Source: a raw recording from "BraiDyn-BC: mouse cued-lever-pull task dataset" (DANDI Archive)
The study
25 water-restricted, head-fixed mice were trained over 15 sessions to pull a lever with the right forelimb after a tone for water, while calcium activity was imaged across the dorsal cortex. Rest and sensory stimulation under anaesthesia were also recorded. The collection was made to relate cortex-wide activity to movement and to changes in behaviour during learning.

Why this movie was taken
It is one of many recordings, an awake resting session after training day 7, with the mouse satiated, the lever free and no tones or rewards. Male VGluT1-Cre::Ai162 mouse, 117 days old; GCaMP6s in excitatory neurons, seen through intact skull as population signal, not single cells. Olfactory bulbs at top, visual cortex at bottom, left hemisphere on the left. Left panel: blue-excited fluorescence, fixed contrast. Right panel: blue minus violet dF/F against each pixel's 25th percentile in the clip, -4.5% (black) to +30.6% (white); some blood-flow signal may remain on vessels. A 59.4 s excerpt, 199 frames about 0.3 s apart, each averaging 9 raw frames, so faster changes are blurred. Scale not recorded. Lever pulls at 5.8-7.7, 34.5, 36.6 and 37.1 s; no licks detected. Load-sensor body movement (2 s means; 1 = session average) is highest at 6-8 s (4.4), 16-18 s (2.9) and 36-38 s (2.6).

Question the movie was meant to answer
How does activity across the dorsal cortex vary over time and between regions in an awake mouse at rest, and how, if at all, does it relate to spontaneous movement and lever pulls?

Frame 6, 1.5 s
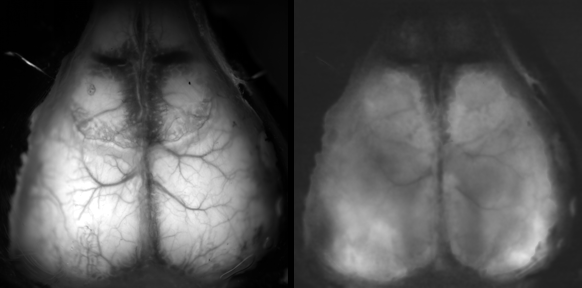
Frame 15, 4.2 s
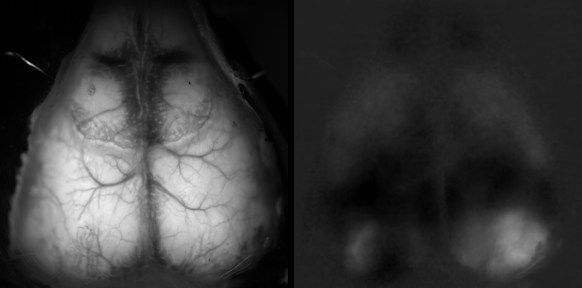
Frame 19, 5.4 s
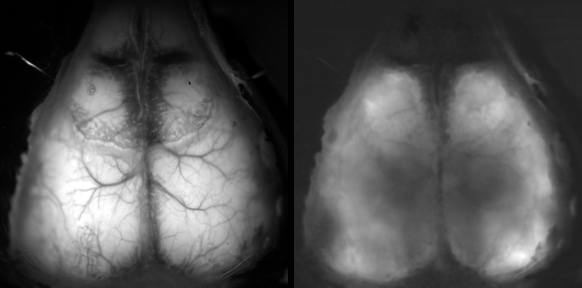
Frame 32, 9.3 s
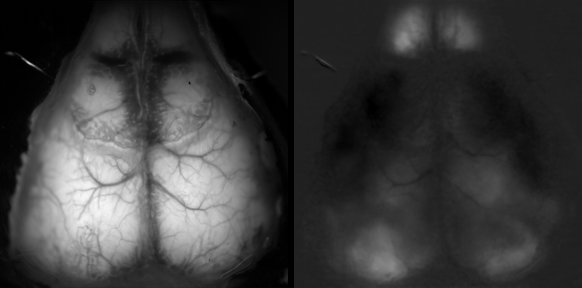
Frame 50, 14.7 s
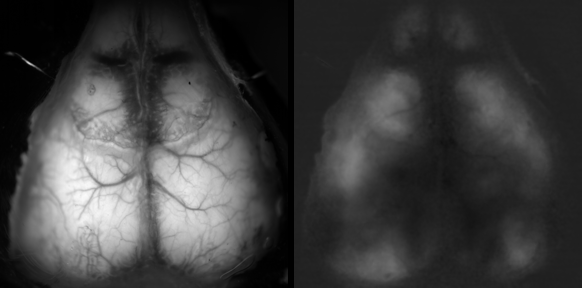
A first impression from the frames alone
Abrupt, repeated bilateral bursts in a satiated resting mouse, mostly unrelated to pulls. Seen: about 15 broad bursts in 59 s. Many rise from near or below baseline within one 0.3 s frame and collapse within about a second (40.2, 46.5, 51.0 s). The notes report no comparable frontal transients in two rest clips from other mice and fewer in two task clips from this mouse. Known: sub-second whole-cortex events can be arousal or movement related, slow-wave-like in drowsiness, or interictal-like in some widespread-GCaMP6 lines. Inference: strong visual recruitment and variable shape fit the tabulated interictal pattern poorly, but the movie cannot decide. If interictal-like, the animal would be unsuitable for resting-state conclusions.

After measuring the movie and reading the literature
One still mouse's cortex shows brief, broad bursts
In a one-minute recording of one resting mouse, most of the upper surface of the brain brightened on both sides for about half a second in 12 large bursts, all while the body was fairly still; the bursts are real, but whether they reflect drowsiness, an epilepsy-like discharge or unseen facial movement has not been tested.

The tests that would settle the cause could not be run: full-rate widths, pupil and face video, electrical recording and the paper's Fig. S2. What follows shows the bursts, not their mechanism.

The bursts are real. Thirteen cortex-wide peaks exceed 8% prominence in 59 s, and 12 of 13 are narrow, 0.50-0.86 s. They are present in uncorrected blue fluorescence, with little change in bulb or background and no image shift. Frontal, lateral somatosensory and visual cortex rise about 15%, medial limb/trunk and retrosplenial cortex less than half that.

The 12 occur in a fairly still animal: 12 of 12 lie in bins with movement <=0.8, as do 20 of 30 bins (circular shift P=0.01, threshold chosen afterwards). With smaller bursts it is 19 of 21. Stillness is not enough, because two other resting mice show none in 34 and 44 quiet seconds. Of 5 other movies, 1 repeats the large bursts: the same mouse at day 13, with three, one of them at a lever pull and with another map. Smaller or regional narrow transients occur in one other mouse, 942, so the difference between mice is one of size and rate, in one clip each.

I favour a synchronised low-arousal state (50%). Maps vary, and 9 of 22 large frontal peaks leave visual cortex near silent. Against a simple slow oscillation, intervals are irregular, the spectrum has no single peak, and visual recruitment splits into two groups with 3 of 22 between. Interictal-like discharge (30%) shares size, rate, bilaterality and low activity afterwards, but Steinmetz et al. describe stereotyped, periodic events usually weak in visual cortex. Unseen facial movement (17%) is untested.

Processing limits matter. Averaging nine raw frames lowers and widens brief events: the measured widths fit a true Gaussian near 0.4-0.5 s or a half-decay near 0.2 s. It also exaggerates one-frame rises, and the per-clip baseline affects apparent troughs. It could not create the bursts or their bilateral pattern. The one-minute excerpt could misstate their rate.

The source paper states that its animals showed no aberrant short, large calcium activity, without the parts I read saying whether this session was checked. The nearest opened paper is Steinmetz et al. (PMC5604087). What is left as new is an unexplained burst pattern, with strong visual recruitment, in one VGluT1-Cre;Ai162 mouse. Calling the animal unsuitable for resting-state work is not supported, but its clip should not be pooled before the 30 Hz distributions and videos are examined.

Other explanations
1. Interictal-like discharge, about 30%. For: >10% dF/F; 12 large bursts in 59 s (0.2 Hz), inside 0.1-0.5 Hz; shortest large frontal interval 0.9 s; bilateral; large-and-narrow group; low activity afterwards; recurs in the same mouse; 0 of 3 other mice at this size. Against: visual cortex as strong as frontal, while Steinmetz et al. report it usually lower; variable maps; irregular intervals, while theirs are characteristically periodic; the source authors report no such activity. Prominences of the 20 narrow peaks >6% run 6.1-17.5% with one step from 8.0 to 9.9, too few to prove or exclude two populations. Width is undecided: measured values fit a Gaussian near 0.4-0.5 s or a half-decay near 0.2 s.
2. Facial, whisker or eye movement, or brief arousals, not recorded here, about 17%. For: load-sensor bins are 2 s; 34.2 s here and 12.9 s in 908 sit at pulls. Against: 12 of 12 large bursts in quiet bins, different map from the long-pull period.
3. Flash, image motion, blood-flow or processing artefact, about 3%. Against: flat bulb and background, blue-only trace, sub-pixel shifts.

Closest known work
Nearest: PMC5604087 (Steinmetz 2017, opened). Same: brief, bilateral, >10% dF/F widefield events near 0.1-0.5 Hz in some GCaMP6 lines. Differs: theirs were matched to LFP, stereotyped, periodic and usually weak in visual cortex. VGluT1-Cre;Ai162 is not in its Table 2 (Slc17a7;Camk2a-tTA;Ai93 1/5, Slc17a7;Ai95 0/7). Left as new: only an unexplained burst pattern in one VGluT1-Cre;Ai162 mouse, with strong visual recruitment.
PMC5401891 (Shimaoka 2017, opened, passages): global waves over >=50% of cortex in several motifs. Differs: voltage, recovery from barbiturate.
PMC9722264 (Schwalm 2022, opened, passages): slow-wave bursts with refractory periods, including Emx1-Cre;Ai162 mice, no epileptiform activity seen. Differs: sedation in the widefield work.
PMC6510533 (Shimaoka 2019, opened, passages): bilateral ongoing activity in awake mice. Differs: task, no such isolated bursts in passages read.
PMC9653484 (Wang 2022, opened, passages): head-fixed widefield calcium with EEG across sleep and wake. Differs: Thy1 line, state-specific regional patterns.
PMC7758068 (not opened, search abstract only): head-fixed mice often fall asleep during imaging.

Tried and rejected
Rejected: repeated frames, flash, image motion, violet-channel artefact; stillness as sufficient cause; long lever pulls as the cause of the 12 large bursts; one stereotyped map, though the lowest correlations partly reflect the trough frame used as baseline.
Went against specificity to this mouse: 942, another mouse, has 2 cortex-wide narrow peaks >6%, 4 narrow visual peaks >10% (this clip 13) and 8 frontal peaks >10%, none of the frontal ones narrow; 899 has 5 narrow visual peaks >10%. In 908 the 12.9 s event coincides with a pull, lies in a bin of 1.1 and has another map (r=0.26 and 0.44 with the other two, which agree at 0.90).
Undecided: width at 0.3 s sampling. Not available: Fig. S2, raw frames, videos, electrophysiology.

